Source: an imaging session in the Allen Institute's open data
# A repeated film quiets a set of inhibitory cells in layer 1 of visual cortex, and new footage revives them

A mouse watched the same 81-second film twenty times in a row, with no task and no reward. Averaged together, the inhibitory neurons in its primary visual cortex hardly registered the repetition: their calcium signal moved by about 3%. That steady average hid an exchange. A set of cells in layer 1 lost more than a quarter of their signal, while a scattered set of deeper cells gained about a quarter. The two changes grew at a similar pace and were largest in the same scenes. When the loop ended and different footage appeared, the pattern that had taken many minutes to build reversed within seconds.

The simplest reading is that part of the inhibitory network tracks how familiar the current scene is. It rests on one loop, in one session, in one mouse, and a change in alertness may contribute.

## The circuit and the experiment

Cortical inhibitory neurons divide their work by target. From other studies, parvalbumin cells inhibit the bodies of excitatory pyramidal neurons, somatostatin cells inhibit their dendrites, and VIP cells mainly inhibit other inhibitory cells. Layer 1, at the surface, holds the tips of pyramidal dendrites and receives feedback from distant areas. Its own sparse neurons are inhibitory, and many of them, marked by the gene NDNF, inhibit those dendritic tips. Which class is active therefore helps decide which inputs a pyramidal cell responds to.

In this four-month-old male, the calcium indicator jGCaMP8s was targeted to inhibitory neurons of all classes. Eight planes, 400 µm wide and from 44 to 316 µm deep, were imaged about 11 times a second. They held 551 distinct cell bodies once repeated views of the same cell were set aside. The 65 cells in the top plane are taken as layer 1. The cells' molecular classes are unknown here, so every class assignment below is a guess.

This was a passive viewing session in a learning study. The mouse saw 26 minutes of clips shown once each, then the looped film for 27 minutes, then 24 more minutes of clips shown once. "New" here means not yet shown in this session; what the clips depicted, and whether the mouse had seen them on earlier days, is unknown. The mouse was unusually busy on its running disc, moving 78% of the time and averaging 21 cm/s. Unless stated otherwise, the percentages below are approximate changes in a cell's fluorescence after allowing for running. They are not firing rates.

## What this session shows

### 1. New footage rearranges the inhibitory population within seconds

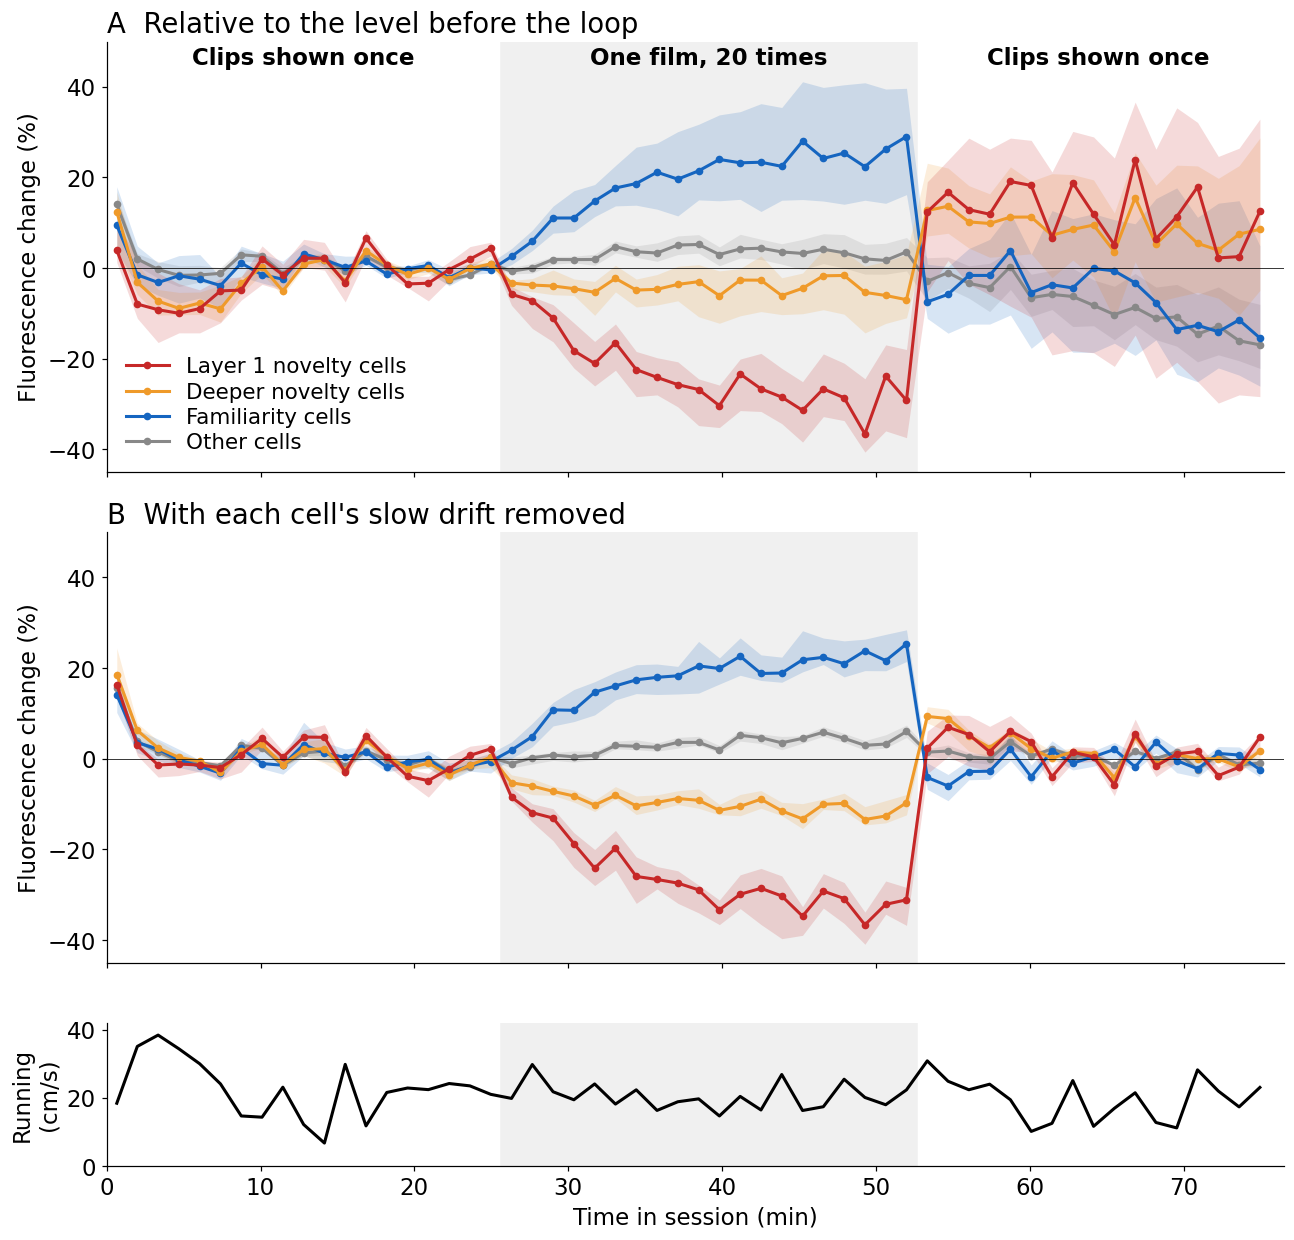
*Median fluorescence of each group. A: relative to the 11 minutes before the loop, including the effects of drifting focus. B: relative to each cell's own slow trend through the once-only clips, which sets those periods near zero. Each point spans 81 seconds, and bands show the uncertainty across cells.*

The sharpest rearrangement in the session came at the end of the loop. Between the 2.7 minutes before and the 2.7 minutes after, 110 cells (20%) became clearly more active and 48 (9%) clearly less active. "Clearly" means by more than three times the cell's usual change between such periods. I call the first set novelty cells and the second familiarity cells, as descriptions of the two ends of a continuum. Novelty cells rose by a median of 29%, and familiarity cells fell by 23%. The excess of novelty cells is not firm: with a stricter allowance for running, the two sets number about 80 each.

Ordinary changes of footage did much less. Elsewhere among the once-only clips, typically 1% of cells changed this much, and at most about a tenth. At the start of the loop, when the film was just one more new clip, the figure was also 1%. What seems to have mattered was leaving a film that had been repeated.

About 2.5 seconds into the new clip, the population's pattern of activity already stood more than three standard deviations from its pattern at earlier restarts of the loop. The layer 1 novelty cells had by then regained their pre-loop level, although the mouse also broke into a run at that moment. The fall of the familiarity cells is harder to time, because they dipped for about seven seconds at every restart. This time they did not rebound, and they stayed close to the general population for the remaining 24 minutes.

So fast a recovery argues against simple exhaustion of the layer 1 cells, which should need time to wear off. More probably the change belongs to the inputs that the old film engaged, or to a signal that reports whether the scene is known.

### 2. Repetition builds the opposing pattern over about ten minutes

The groups were defined only by what happened around the end of the loop, so their earlier history is a separate test. During the first block of clips they ran together. Once the film began to repeat, they parted.

By viewings 15 to 18, the 27 novelty cells in layer 1 were a median of 28% below their pre-loop level, and 26 of them had fallen. Familiarity cells were 25% above theirs, and 42 of the 48 had risen. The median of the 393 cells in neither group had moved by 3%. On the first viewing both groups stood within about 6% of baseline, so the content of this particular film explains little of the gap.

Both changes followed a flattening curve. The time constant was 5.8 viewings for the layer 1 cells and 6.5 for the familiarity cells, or eight to nine minutes. Weighting the cells differently can shorten these estimates to about four viewings. Since the film came round only every 81 seconds, a memory of its scenes would have to outlast that interval. Gradual synaptic change is a plausible cause.

The focus crept by 5 to 9 µm during the session, slowly brightening some cells and dimming others, often by 20% or more. The exchange survives this. Measured against each cell's own slow trend, the layer 1 novelty cells lost 33% and the familiarity cells gained 22%.

The 83 novelty cells below layer 1 behaved like a weaker version of those above them. Drift largely masks their decline, but against their own trends they faded by a median of 12%, and about nine in ten fell. They then jumped by 20 to 25% when the loop ended. For a few minutes both sets of novelty cells overshot their trends, by about 4% in layer 1 and 9% deeper, perhaps through arousal. In layer 1, the response to new footage was thus almost entirely a recovery of what repetition had taken away.

### 3. The novelty response is concentrated near the surface

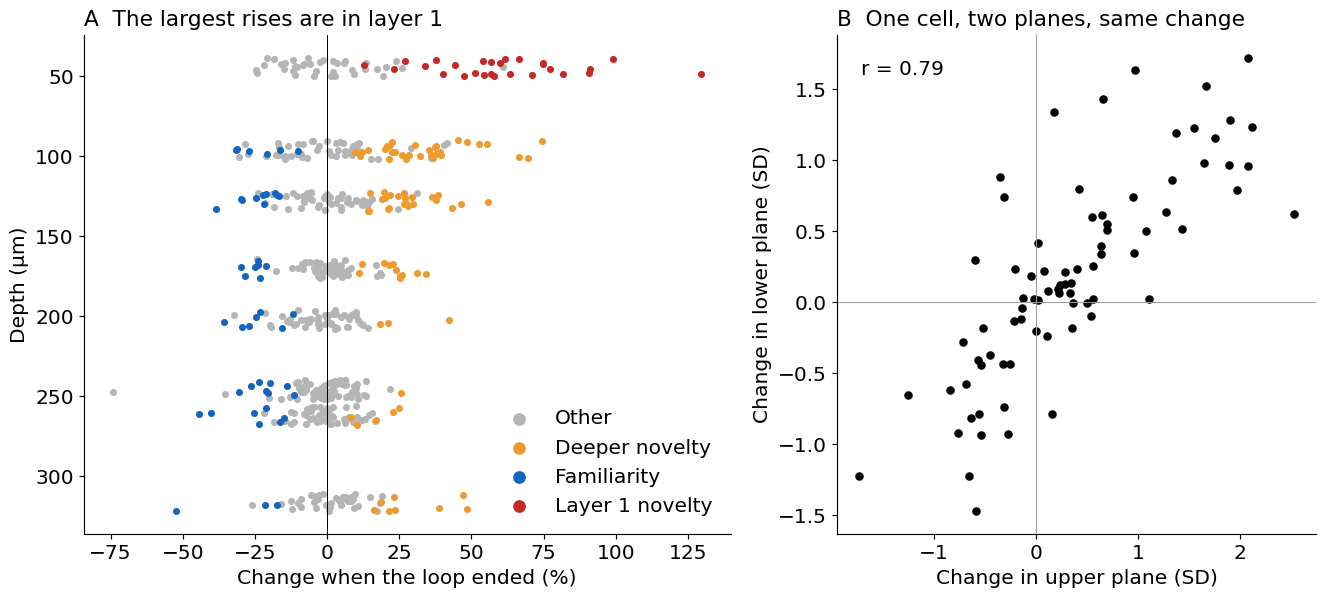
*A: each cell's change at the end of the loop, by depth. B: the same change for cells seen in two neighbouring planes, in units of each trace's usual fluctuation (SD).*

Novelty cells made up 42% of cells at 44 µm, 37% at 96 µm, 29% at 128 µm and 17% at 170 µm. Below 200 µm they were 7% or fewer. Those in layer 1 also rose furthest, by a median of 58%. Familiarity cells were absent from layer 1 and made up 6 to 13% of every deeper plane. Dimmer signals at depth do not explain the gradient. Among the half of cells with the cleanest signals, novelty cells were 49% of layer 1 and 3% of the deep planes.

Layer 1 itself was divided. Its other 38 cells, mixed in among the novelty cells, changed by a median of only −3% at the switch. The novelty cells had slightly larger bodies, with outlines of 182 against 159 µm². Layer 1 is known to contain several inhibitory types (Bugeon and colleagues, 2022), and this split may separate them.

A jolt in focus at the switch could have brightened some cells and dimmed others. Cells that straddled two planes provide a test, because a shift in focus would brighten one view and dim the other. Across 79 such pairs of views, the changes at the switch agreed, with a correlation of 0.79. The pattern of changes was also nearly identical whether or not the glow of surrounding fibres was subtracted (correlation 0.99), although leaving that glow in roughly halves the percentage that familiarity cells gained during the loop.

### 4. The two groups change in the same scenes, in opposite directions

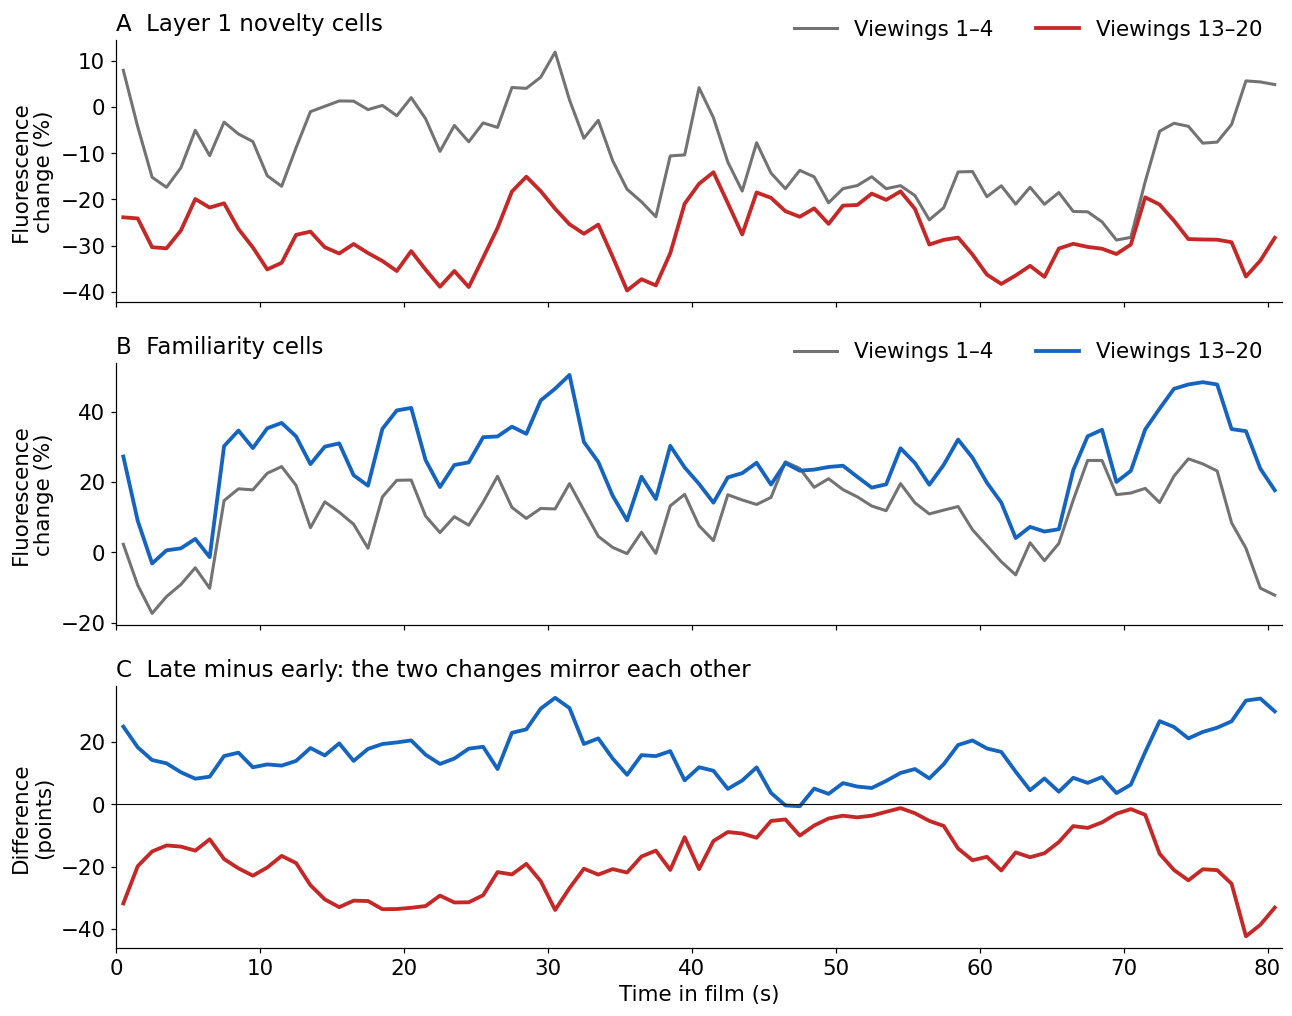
*Average activity through the film in early and late viewings (A, B), and the difference between them (C).*

Repetition did not turn the groups up or down evenly. In some seconds of the film the layer 1 cells lost more than 30 percentage points, and in others almost nothing. Familiarity cells gained most near 30 seconds and in the last ten seconds, and hardly at all near 47 seconds. These profiles repeated across separate sets of viewings, with correlations of 0.89 for the layer 1 cells and 0.72 for the familiarity cells. For cells in neither group the correlation was only 0.14. The deeper novelty cells lost activity in much the same scenes as those in layer 1 (correlation 0.70).

The gains and losses roughly mirrored each other. Where familiarity cells gained most, layer 1 cells lost most, with a correlation of −0.66 when each group was measured on different viewings. Sliding one profile against the other by five seconds or more never gave a value beyond −0.37. The mirror was weaker without the allowance for running (−0.49), and marginal if the surrounding glow was also left in.

The two groups changed by different rules. Layer 1 cells lost most at the moments that had first driven them best, 27 points against 11 at their weakest moments. Familiarity cells gained about 16 points at their initially strong and weak moments alike, so repetition did not simply amplify their first responses. They gained most where the layer 1 cells had at first been most active (correlation about 0.6).

Drifting focus does not explain the mirror, which remained when each cell's overall brightness was equalised across viewings. The pattern is what one would expect if familiarity cells, increasingly driven by certain scenes, inhibited the layer 1 cells. It is also what a common input with opposite effects on the two groups would produce, such as a burst of alertness that striking scenes evoke at first and later cease to evoke. The groups' average responses to the film were in fact mildly alike, so the opposition lies in how they change, on top of some shared visual drive.

### 5. The groups existed before anything was repeated

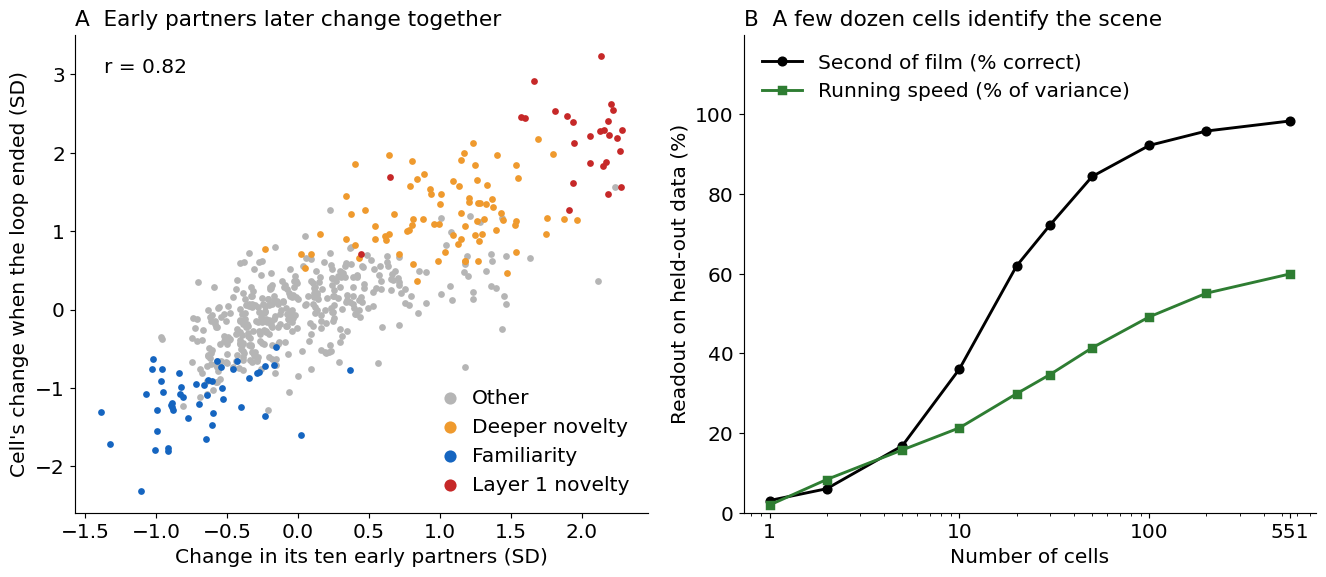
*A: each cell's change at the end of the loop, against the average change of the ten cells it most resembled before the loop. B: how well random sets of cells report the film and running speed.*

During the opening clips, each cell had partners whose activity rose and fell with its own. The later behaviour of its ten closest partners predicted its response at the end of the loop, about half an hour on, with a correlation of 0.82. The same partners also predicted ordinary changes among the later clips, though less well (0.3 to 0.6). Shuffling cells within each depth gave 0.15 on average and never more than 0.31. A cell's five nearest physical neighbours predicted nothing beyond depth (−0.05). The groups are interleaved in the tissue, with no sign of patches.

The layer 1 novelty cells formed an especially tight group. With the film's average effect and running removed, their remaining fluctuations correlated at 0.39 with one another and at 0.27 with the deeper novelty cells. They correlated at only 0.07 with other layer 1 cells, and at −0.08 with familiarity cells. The average for all pairs was 0.06.

Distance mattered much less than membership. Within a plane, shared fluctuation fell from 0.11 for cells 15 to 50 µm apart to 0.06 beyond 300 µm. It fell by a similar amount over 200 µm or more of depth. Similarity of film responses barely changed across a plane, from 0.22 to 0.20, but dropped to 0.13 between cells far apart in depth.

Repetition therefore appears to act on standing groups of cells, perhaps cell types with their own inputs. Electrical coupling, known among layer 1 neurogliaform cells, could add to the coherence of the superficial group.

### 6. The same cells keep a detailed account of the film

These inhibitory cells carried much more than a general activity level. Of the 551, 546 followed the film more reliably than chance. For the median cell, the average responses on odd and even viewings correlated at 0.89.

On held-out viewings, ten random cells identified which of the film's 81 seconds was on screen 36% of the time, against a chance level of 1.2%. Twenty cells reached 62%, fifty reached 84%, and the whole population reached 98%. The population's mean activity managed only 3%, and running alone was near chance. The information lies in the differences between cells, probably because each pools its own set of tuned excitatory neighbours.

This account largely survived repetition. With slow changes in level set aside, a readout learned on the first five viewings was 90% correct on the last five. Familiarity cells were the most informative group: twenty of them gave 69%, against 52% for twenty layer 1 novelty cells. The layer 1 cells also changed the shape of their response most. Their early and late time courses correlated at about 0.5, compared with 0.75 for cells in neither group. Most of the network keeps reporting what is on screen while a minority also changes as the film is repeated.

### 7. Running lifts most cells but does not account for the exchange

Activity rose with running in 83% of cells and fell in 5%. The median cell was 20% brighter during sustained running than at rest. This agrees with earlier work showing that running recruits several inhibitory classes during visual stimulation (Pakan and colleagues, 2016), probably through arousal-related inputs and stronger local excitation. Running accounted for about two thirds of the average correlation between cells' trial-to-trial fluctuations, which fell from 0.17 to 0.06 without it.

Even in this restless mouse, vision was the stronger influence. During the loop, the film predicted 36% of the median cell's variance and running 10%. Fifty cells recovered 41% of the variance in running speed, and all cells together 60%.

Behaviour did change around the loop. Speed showed no reliable trend across the twenty viewings, but the mouse moved 88% of the time in the first five and 77% in the last five. At the switch it went from moving 71% of the time to 99%, and from 20 to 28 cm/s. Running also lifted the layer 1 novelty cells more than the familiarity cells, by 33% against 12%.

Across the population, however, a cell's gain from running said little about its response to the switch, with a correlation of about 0.2 before any allowance for running and 0.05 after. When only moments of steady running at similar speeds were compared, the pattern of change was nearly the same (correlation 0.93). An early five-minute run at 34 cm/s did not lift the novelty cells above baseline. The exchange also showed when the mouse stood still: resting layer 1 novelty cells were about 20% below baseline before the loop, 42% below in its later part, and 13% below afterwards.

Locomotion therefore does not explain the exchange. No pupil measurements were available, however, so a form of alertness that running does not reveal remains possible.

## What is known, and what is a guess

Other work has found opposing effects of familiarity on inhibitory classes, mostly across days. In layer 4 of visual cortex, somatostatin cells become more active for a familiar grating while parvalbumin cells disengage (Hayden and colleagues, 2021). VIP cells are driven by novel images and suppressed by familiar ones (Garrett and colleagues, 2020). In auditory cortex, layer 1 NDNF cells are inhibited by somatostatin cells, and their responses shrink when sounds are repeated without predicting anything (Abs and colleagues, 2018).

This session shows an exchange of that kind developing within minutes, during passive viewing, in cells recorded side by side. One expectation was not met. The deep planes should contain many parvalbumin cells, yet few cells there preferred new footage. That change may need days, or may belong to deeper layers.

My guess is that the familiarity cells are somatostatin cells and that the layer 1 novelty cells are NDNF cells. The deeper novelty cells may be VIP cells, or relatives of the layer 1 cells with which they fade and fluctuate. Repetition would strengthen the drive from some of the film's excitatory neurons onto somatostatin cells, which would then suppress the NDNF cells during those scenes. New footage would engage different excitatory neurons and lift the suppression at once. Because somatostatin cells also send axons to layer 1, total inhibition there need not fall. Control over the pyramidal dendrites would instead pass between two sources of inhibition according to whether the scene is known.

The weak moment-to-moment opposition between the groups (−0.08) gives only slight support to a direct connection, and no excitatory cells were recorded. The decisive missing test is a return to the looped film after the new clips. A stored memory of the film should bring the familiar pattern back immediately, whereas a passing state of boredom would have to build up again.

